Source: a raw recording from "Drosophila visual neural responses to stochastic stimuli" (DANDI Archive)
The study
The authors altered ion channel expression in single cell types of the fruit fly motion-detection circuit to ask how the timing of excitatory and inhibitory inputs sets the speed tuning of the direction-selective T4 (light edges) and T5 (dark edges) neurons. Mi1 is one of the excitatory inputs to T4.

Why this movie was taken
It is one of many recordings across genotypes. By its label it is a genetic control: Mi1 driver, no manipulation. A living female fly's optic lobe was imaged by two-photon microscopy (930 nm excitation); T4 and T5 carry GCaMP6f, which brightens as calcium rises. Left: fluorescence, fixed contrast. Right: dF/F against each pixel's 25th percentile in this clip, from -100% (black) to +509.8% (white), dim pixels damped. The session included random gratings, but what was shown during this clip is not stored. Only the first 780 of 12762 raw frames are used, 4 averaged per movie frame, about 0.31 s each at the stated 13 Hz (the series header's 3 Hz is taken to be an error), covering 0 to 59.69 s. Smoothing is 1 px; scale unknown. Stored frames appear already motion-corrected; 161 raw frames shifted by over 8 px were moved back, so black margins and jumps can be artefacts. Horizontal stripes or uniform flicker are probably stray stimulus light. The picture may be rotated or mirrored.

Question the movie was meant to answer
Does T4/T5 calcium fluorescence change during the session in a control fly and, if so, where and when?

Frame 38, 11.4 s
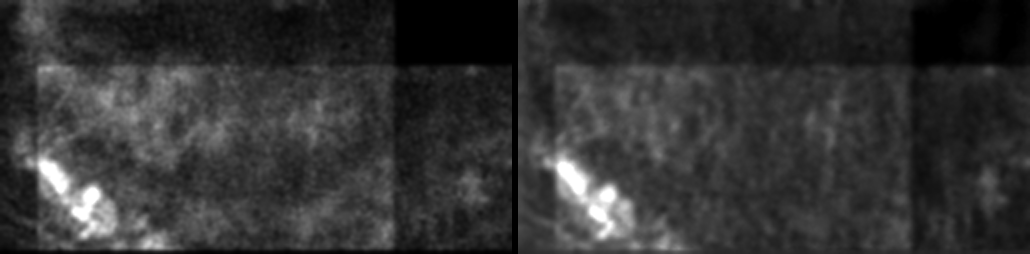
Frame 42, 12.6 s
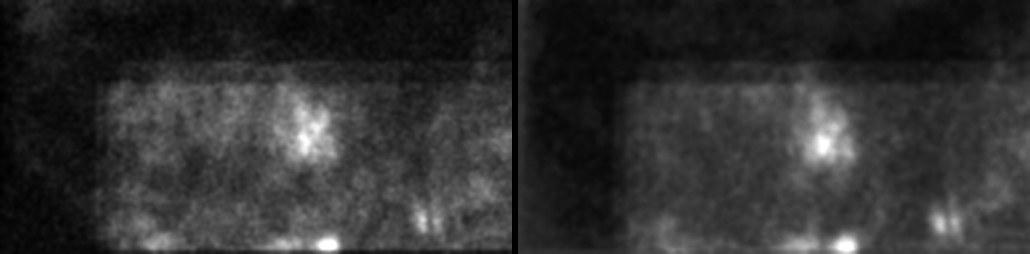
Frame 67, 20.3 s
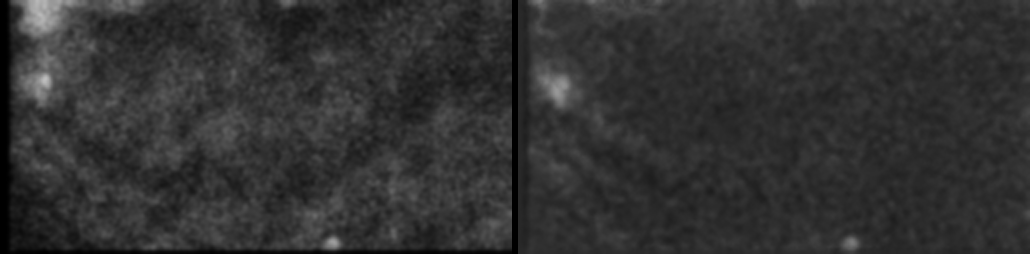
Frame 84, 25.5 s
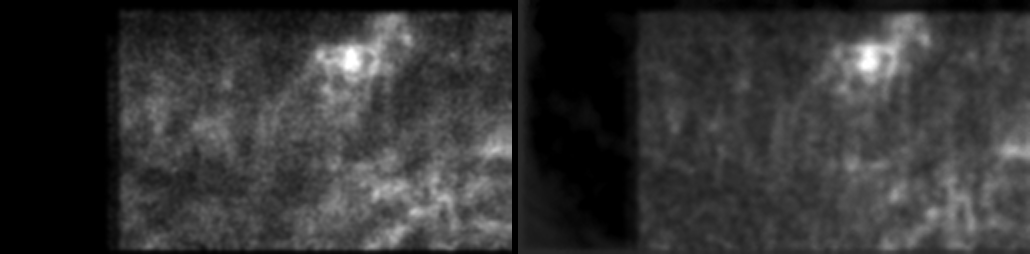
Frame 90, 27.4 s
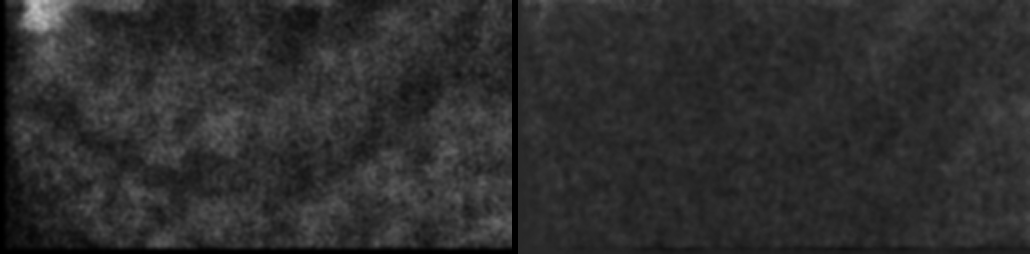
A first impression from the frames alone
Sweeps in opposite directions seem to light different, adjacent sublayers of the strip. Seen: in the sweeps away from the bright corner (11.4-11.7 and 23.7 s) the beaded bright arbors lie along the outer part of the band. In the sweeps toward the corner (35.4-35.7 and 47.7 s) the bright mesh lies clearly further inward, closer to the dark gap. In the close-ups the quiet neuropil texture at 23.7 s sits close to its usual place, while the strip is offset by much more than that residual shift. The notes treat this as one strip whose activity reverses. Established: T4/T5 axons with opposite preferred directions end in different, adjacent lobula plate layers. Inference: the strip may be two neighbouring direction-specific layers. That would tentatively assign lobula plate anatomy, which the notes left open, and would be direct evidence of direction opponency without any stimulus record. Caution: the away sweeps fall in displaced frames, so a local depth shift or warp could mimic the offset.

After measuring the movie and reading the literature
Opposite sweeps light two adjacent fly-brain layers
In five of six flies examined, activity of motion-sensing cells travelling one way along a curved band lit one thin sheet and activity travelling the other way lit the sheet beside it, as expected from the textbook layering of direction-tuned cells.

T4 and T5 cells each prefer one of four cardinal directions, and their axons end in the lobula plate layer matching that preference (PMC5582866). An edge crossing the visual field should therefore send activity along one layer, and the reverse edge back along its neighbour. The first reader suspected this but feared a motion artefact.

What could not be tested comes first. There is no stimulus record or layer marker, and both away sweeps precede both toward sweeps, so direction and time are confounded here. An attempt to use the clip's last seconds as a repeat failed.

The offset itself is real. Both away sweeps lie about 24-49 enlarged pixels further out than both toward sweeps after registration on quiet texture, including in undisplaced frames 41, 77 and 80. Peak times run in opposite orders along the band (rho +0.91, +0.94, -0.94, -0.87); without displaced frames away B is borderline (rho +0.72, p 0.052).

It repeats in 4 of 5 other flies. Across the five positive flies, all 20 opposite-event pairs differ in depth by 12-37 px, against 0.5-7 px for the 10 same-sense pairs, and 19 of 20 events travel as expected. One control fly, 15982668, fails both tests, with events 3-4 of the wrong sign; event 2 of 15982809 does not sweep. Since one of the five is a slowpoke-overexpressing fly, the pattern is not confined to controls, but one fly says nothing about that genotype.

Processing is an unlikely source. Averaging four raw frames makes ghost edges in frames 38 and 79 and smears the sweep along its path, but would not put opposite sweeps at different depths. It is single-plane imaging, not a projection. Displaced frames could shift a lane, yet undisplaced ones agree. The excerpt matters most: 780 of 12762 raw frames hold one block of each direction. A focus change is unlikely in this movie (quiet texture 0.83), but texture is less stable in three others (0.54-0.69).

The best reading is two adjacent direction-specific layers, probably the horizontal pair. That the band is lobula plate, and that edges drove it, is inferred. 'Opponency' is not shown: nothing here measures suppression. Segregation is also imperfect, since the outer lane lights near the corner at the end of one toward sweep and the inner lane lights partly during away sweeps.

This is ordinary biology. PMC5047565 already imaged sublayer-specific T4/T5 responses to cardinal motion. The source paper was not readable. What remains is a practical note: the band is probably lobula plate, and these events are probably direction probes.

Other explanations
(a) Displacement, warp or registration: about 0.02. The offset persists in undisplaced frames 41, 77 and 80 and in 15982649, which has 2 displaced frames in all. Warp confined to the strip was not measured.
(b) Change of focal depth between events 2 and 3: about 0.04. Quiet band texture across the switch correlates 0.83 (main) and 0.91 (15982649), but only 0.62 in 15983084 and 0.69 in 15983024, and 0.54 (before events 2 vs 4) in 15982809. It cannot be dismissed from texture in those three; it would have to happen in the same sense in five flies and also reverse the travel.
(c) Light vs dark edges (T4 vs T5) choosing the lane rather than direction: about 0.04. T4 and T5 of one preferred direction share a layer (PMC5582866), and travel reverses with lane, but polarity is not stored.
(d) Different cells in one thick layer: about 0.03. Both lanes span the same positions, in the same depth order in five flies.

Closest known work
Nearest opened: PMC5047565 (passages). Two-photon imaging of T4/T5 terminals in the lobula plate; gratings in four cardinal directions activate specific sublayers, described as previously reported. Same: direction-specific sublayers in T4/T5 calcium. Differs: known stimuli, GCaMP5, diagonal motion as the question. Left as new: only that the pattern can be read from these raw recordings without a stimulus record.
PMC5582866 (passages opened): layer 1 front-to-back, 2 back-to-front, 3 upward, 4 downward, citing Maisak et al. 2013 (not opened).
PMC13211874 (passages opened): T4/T5 terminals picked automatically from ON/OFF edges in four directions; not about layer maps.
PMC5997761 and PMC6361130 (abstracts only): layer-specific direction preference as background.

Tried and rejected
Whole-field event-map correlations separate the sets less well because the inner neuropil responds in both directions. Frames 187-195 as a fifth event failed to break the time/direction confound: the clip ends before the sweep reaches the band, and E5 correlates more with events 3-4 than 1-2 in 15982649 and 15983024 (0.23-0.30 vs -0.08 to -0.21), the reverse in the main movie (0.27/0.21 vs about 0), and with neither set in 15983084 and 15982809. This does not support a simple return to event 1. Centroid slopes gave the wrong sign for event 2 of 15983024 (-5.1) because of a spot at the right edge, and used few frames elsewhere; a check replaced them with peak-time tests, in windows that differ for four movies. Band windows were hand-drawn after seeing event maps; they cover both lanes but are not blind. In 15983024 displaced frames could not be excluded automatically, because of its permanent dark border. A check returned nothing and was rerun as a check.

